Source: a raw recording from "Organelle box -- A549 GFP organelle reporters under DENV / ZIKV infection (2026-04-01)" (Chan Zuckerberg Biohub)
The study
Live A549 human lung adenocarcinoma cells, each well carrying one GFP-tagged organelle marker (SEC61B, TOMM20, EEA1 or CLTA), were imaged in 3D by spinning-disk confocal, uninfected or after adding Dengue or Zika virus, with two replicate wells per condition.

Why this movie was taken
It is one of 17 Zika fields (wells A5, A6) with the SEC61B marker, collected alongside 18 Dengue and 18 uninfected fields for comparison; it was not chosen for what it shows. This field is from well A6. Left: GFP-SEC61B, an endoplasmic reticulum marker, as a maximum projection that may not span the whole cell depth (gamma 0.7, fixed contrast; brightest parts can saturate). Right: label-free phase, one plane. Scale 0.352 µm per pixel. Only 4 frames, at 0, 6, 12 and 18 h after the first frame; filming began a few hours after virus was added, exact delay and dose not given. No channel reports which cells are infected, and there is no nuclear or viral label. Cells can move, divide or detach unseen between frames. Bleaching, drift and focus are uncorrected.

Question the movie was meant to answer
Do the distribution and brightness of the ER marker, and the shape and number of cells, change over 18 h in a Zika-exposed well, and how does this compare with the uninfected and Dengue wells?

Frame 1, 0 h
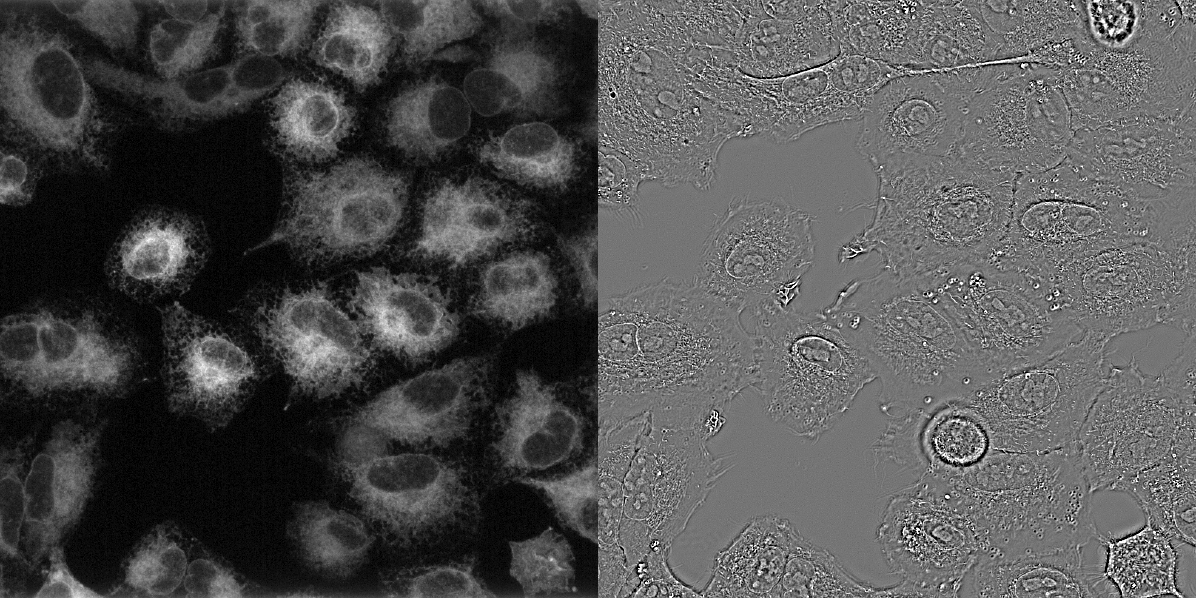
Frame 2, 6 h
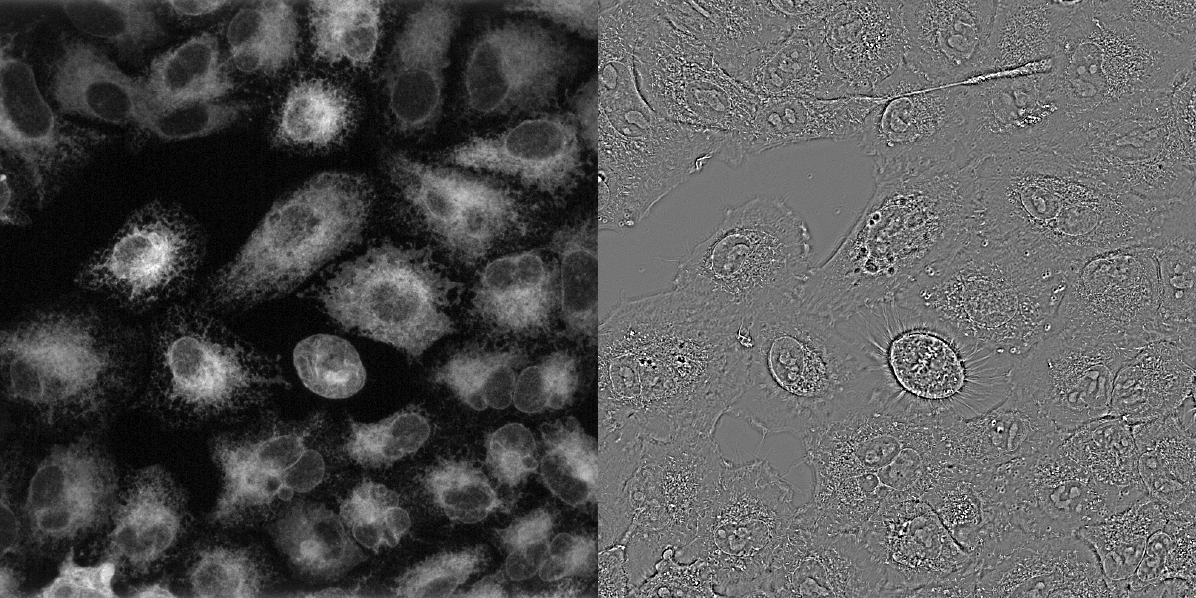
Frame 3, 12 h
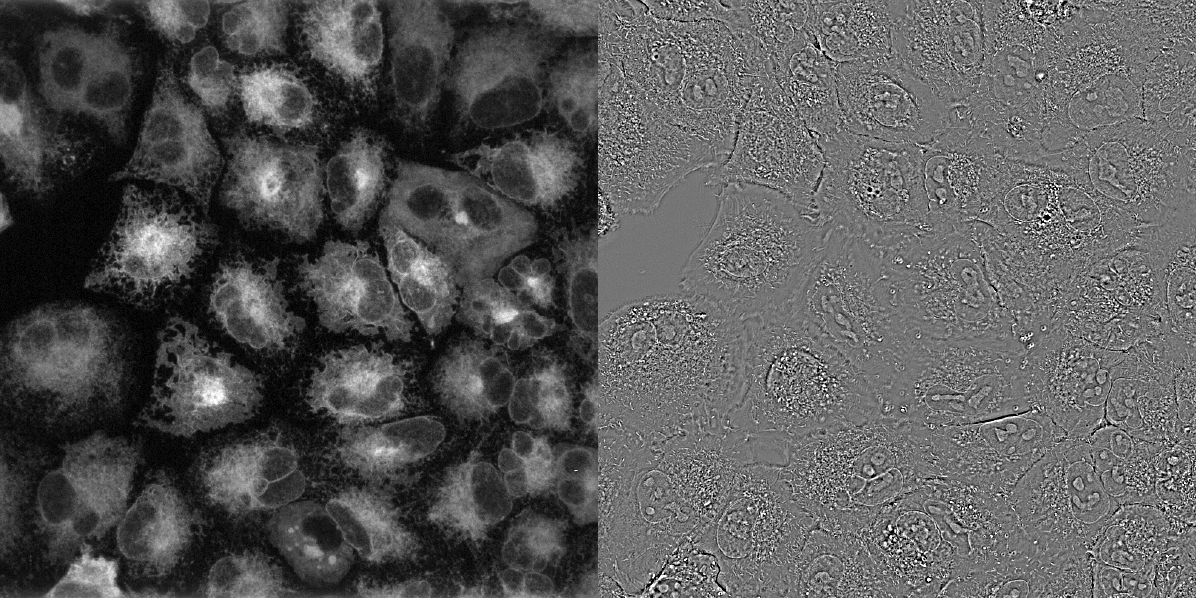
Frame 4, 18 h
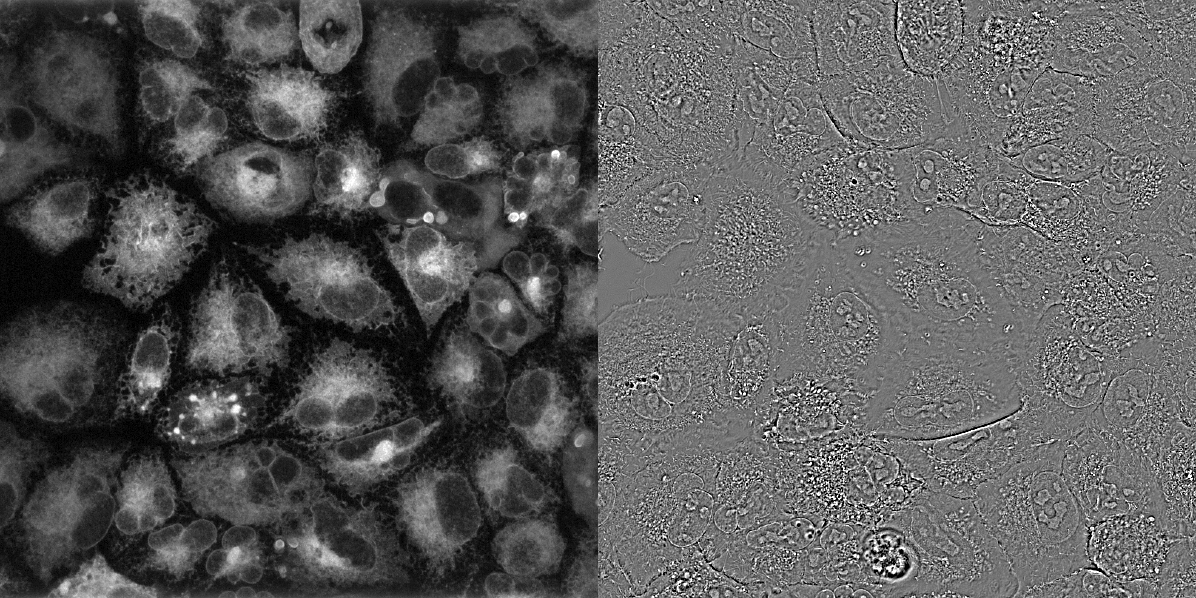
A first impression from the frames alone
ER marker moves from network to diffuse signal and then into several unlike spheres, while the nuclear envelope loses its rim. Seen: the cell at this place has a lacy ER at 0 and 6 h. At 12 h it has even, unresolved SEC61B signal and one clump between its nuclei. At 18 h the same kind of cell carries several smooth bodies beside the nuclei. The bodies differ: at least one looks bright-rimmed with a paler centre, others are dimmer and uniform, and short rod-like pieces lie nearby. The nuclei are unusually dark, with only fragments of bright rim. Known: SEC61B normally labels the nuclear envelope as well as the network, and free GFP is small enough to enter nuclei. Inference: the diffuse signal is excluded from the nuclei, so cleaved GFP is an unlikely explanation. Finely fragmented membrane or mistargeted SEC61B in the cytosol, with part of the membrane packed into whorls, vesicles or swollen ER, fits better. Loss of rim and network together suggests failure of the whole ER system, beyond a local viral factory. Identity across the 6 h gaps is likely but not certain.

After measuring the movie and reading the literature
ER marker turns diffuse, then forms large bodies
In two cells, one in each of two Zika-exposed wells, a label for the cell's internal membrane network became an even haze plus a compact clump and, six hours later, several smooth, partly hollow bodies a few micrometres wide; the sequence was not seen in two uninfected fields, but whether the virus caused it was not tested.

What could not be tested comes first. Nothing marks infected cells, the z-stack is not available and there is no second ER marker, so cause and mechanism are inferred. Three measurements failed to support the description: interior texture at 12 h is ordinary for its brightness (28th-42nd percentile), one rim measure showed no loss and the other failed on control nuclei, and margin widths overlapped. The diffuse state therefore rests on the eye: a lacy, frayed periphery is replaced by an even sheet reaching the margin.

That change is nevertheless plain in the images. The binucleate cell is lacy at 0 and 6 h; at 12 h it is even with one clump between the nuclei, while neighbours keep sharp network. Phase shows interphase nuclei with nucleoli at 12 and 18 h, which excludes mitosis. Nuclear/cytoplasmic signal is 0.32 and then 0.27, which argues against free GFP, although some points marked in neighbour nuclei are as dark. At 18 h the bodies differ: one has a brighter rim (0.81 against 0.61), others are filled, one has a phase outline, and there is a rod.

The full sequence was seen in 2 cells, one in each Zika well: the target and a cell in ZIKV1_1. ZIKV2_2 shows related but different changes, and the Dengue cell with bodies was smooth from the start. Neither of two uninfected fields shows it. Compact bodies rise in all three Zika fields (3 to 25, 3 to 22, 1 to 7) and the Dengue field (1 to 9), but not in controls from first to last frame (5 to 5, 5 to 1). Controls are sparser and few, and one rises from 1 to 5 at the end. Several cells gain bodies with no haze seen, so haze is not shown to be a necessary step.

Maximum projection could hide a rim or blur overlapping network, gamma and reduced size lose fine tubules, and clipping affects the brightest body. They are unlikely to create large filled bodies with a phase outline.

I favour late ER reorganisation in stressed, probably infected cells; "failure of the whole ER system" goes too far. The nearest opened paper, PMC10754076, describes Zika ER converging near the nucleus; PMC8026990 describes Sec61beta whorls in ER stress. The haze-then-bodies order is what remains unreported in the passages and abstracts I read. Two cells make this a lead, to be decided by faster imaging with viral, luminal ER and nuclear envelope markers.

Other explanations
Likelihoods are for the target cell and are not all exclusive.
1. Mitotic ER. For: other smooth cells, including an uninfected one, are rounded with retraction fibres. Against: interphase nuclei with nucleoli at 12 and 18 h. 0.03.
2. Projection effect: network and rim outside the projected depth, or masked by bright cytosol and overlap. For: projection may not span the cell; texture is ordinary and rim measures failed. Against: sharp neighbours, and a similar cell in a second well. 0.2 as the whole account of the haze; masking of the rim alone is quite possible.
3. Cleaved free GFP. For: even haze. Against: nuclei darker than cytosol (0.27-0.32), while flat dim cells have nearly even nuclei. 0.05.
4. GFP-SEC61B in large cytosolic complexes. For: haze and nuclear exclusion. Against: no direct evidence. 0.25.
5. Stress or dying-cell whorls, or GFP-driven stacking, not specific to virus. For: GFP-Sec61beta marks whorls under strong ER stress; bodies occur without haze. Against: sequence absent in two uninfected fields. 0.4 as the route to the bodies.
6. Different cell between frames. Against: both nuclei match from 6 to 12 h. 0.07.

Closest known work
NEAREST OPENED: PMC10754076 (passages): live Zika ER clusters grow, merge and converge into perinuclear replication compartments, about 16-28 h after infection. Same: bright perinuclear ER mass before later changes. Left as new: haze and then micrometre bodies in one cell.
- PMC8026990 (passages): strong ER stress forms Sec61beta-positive whorls; overexpressing Sec61beta does not increase them; cites whorls in herpes-infected cells and GFP-driven stacking. Same: compact Sec61beta bodies. Differs: thapsigargin, NRK cells, no hazy stage in the passages read.
- PMC7708840 (passages): fixed Zika-infected U87 cells with Sec61beta-GFP, dense perinuclear tubular matrix at 48 h. Differs: no network loss or spheres in the passages read.
- PMC9640912 (opened; only reference text returned): abstract reports a live ER reporter in dengue infection.
- PMC8435300 (abstract only): Zika factories with deranged ER.
- PMC6876568 (abstract only): ER fragmentation by reticulon.
- Zika paraptosis-like vacuoles: searched, no primary Zika paper retrieved.

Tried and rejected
- Texture measure: target not distinct from matched ER.
- Margin width: scattered, some rays badly placed.
- Rim measures: first showed no loss, second failed on control nuclei.
- Loose body count: 6-17 per frame in controls; replaced by a stricter count that recovered 4 of 4 known bodies but still counts 1-6 objects in controls.
- Smooth rounded cells set aside as mitotic-like.
- One literature search refused, allowance used.
- Not possible here: z-stack check, infection stain, second ER marker, FRAP, electron microscopy. Not done: blind cell-by-cell count.

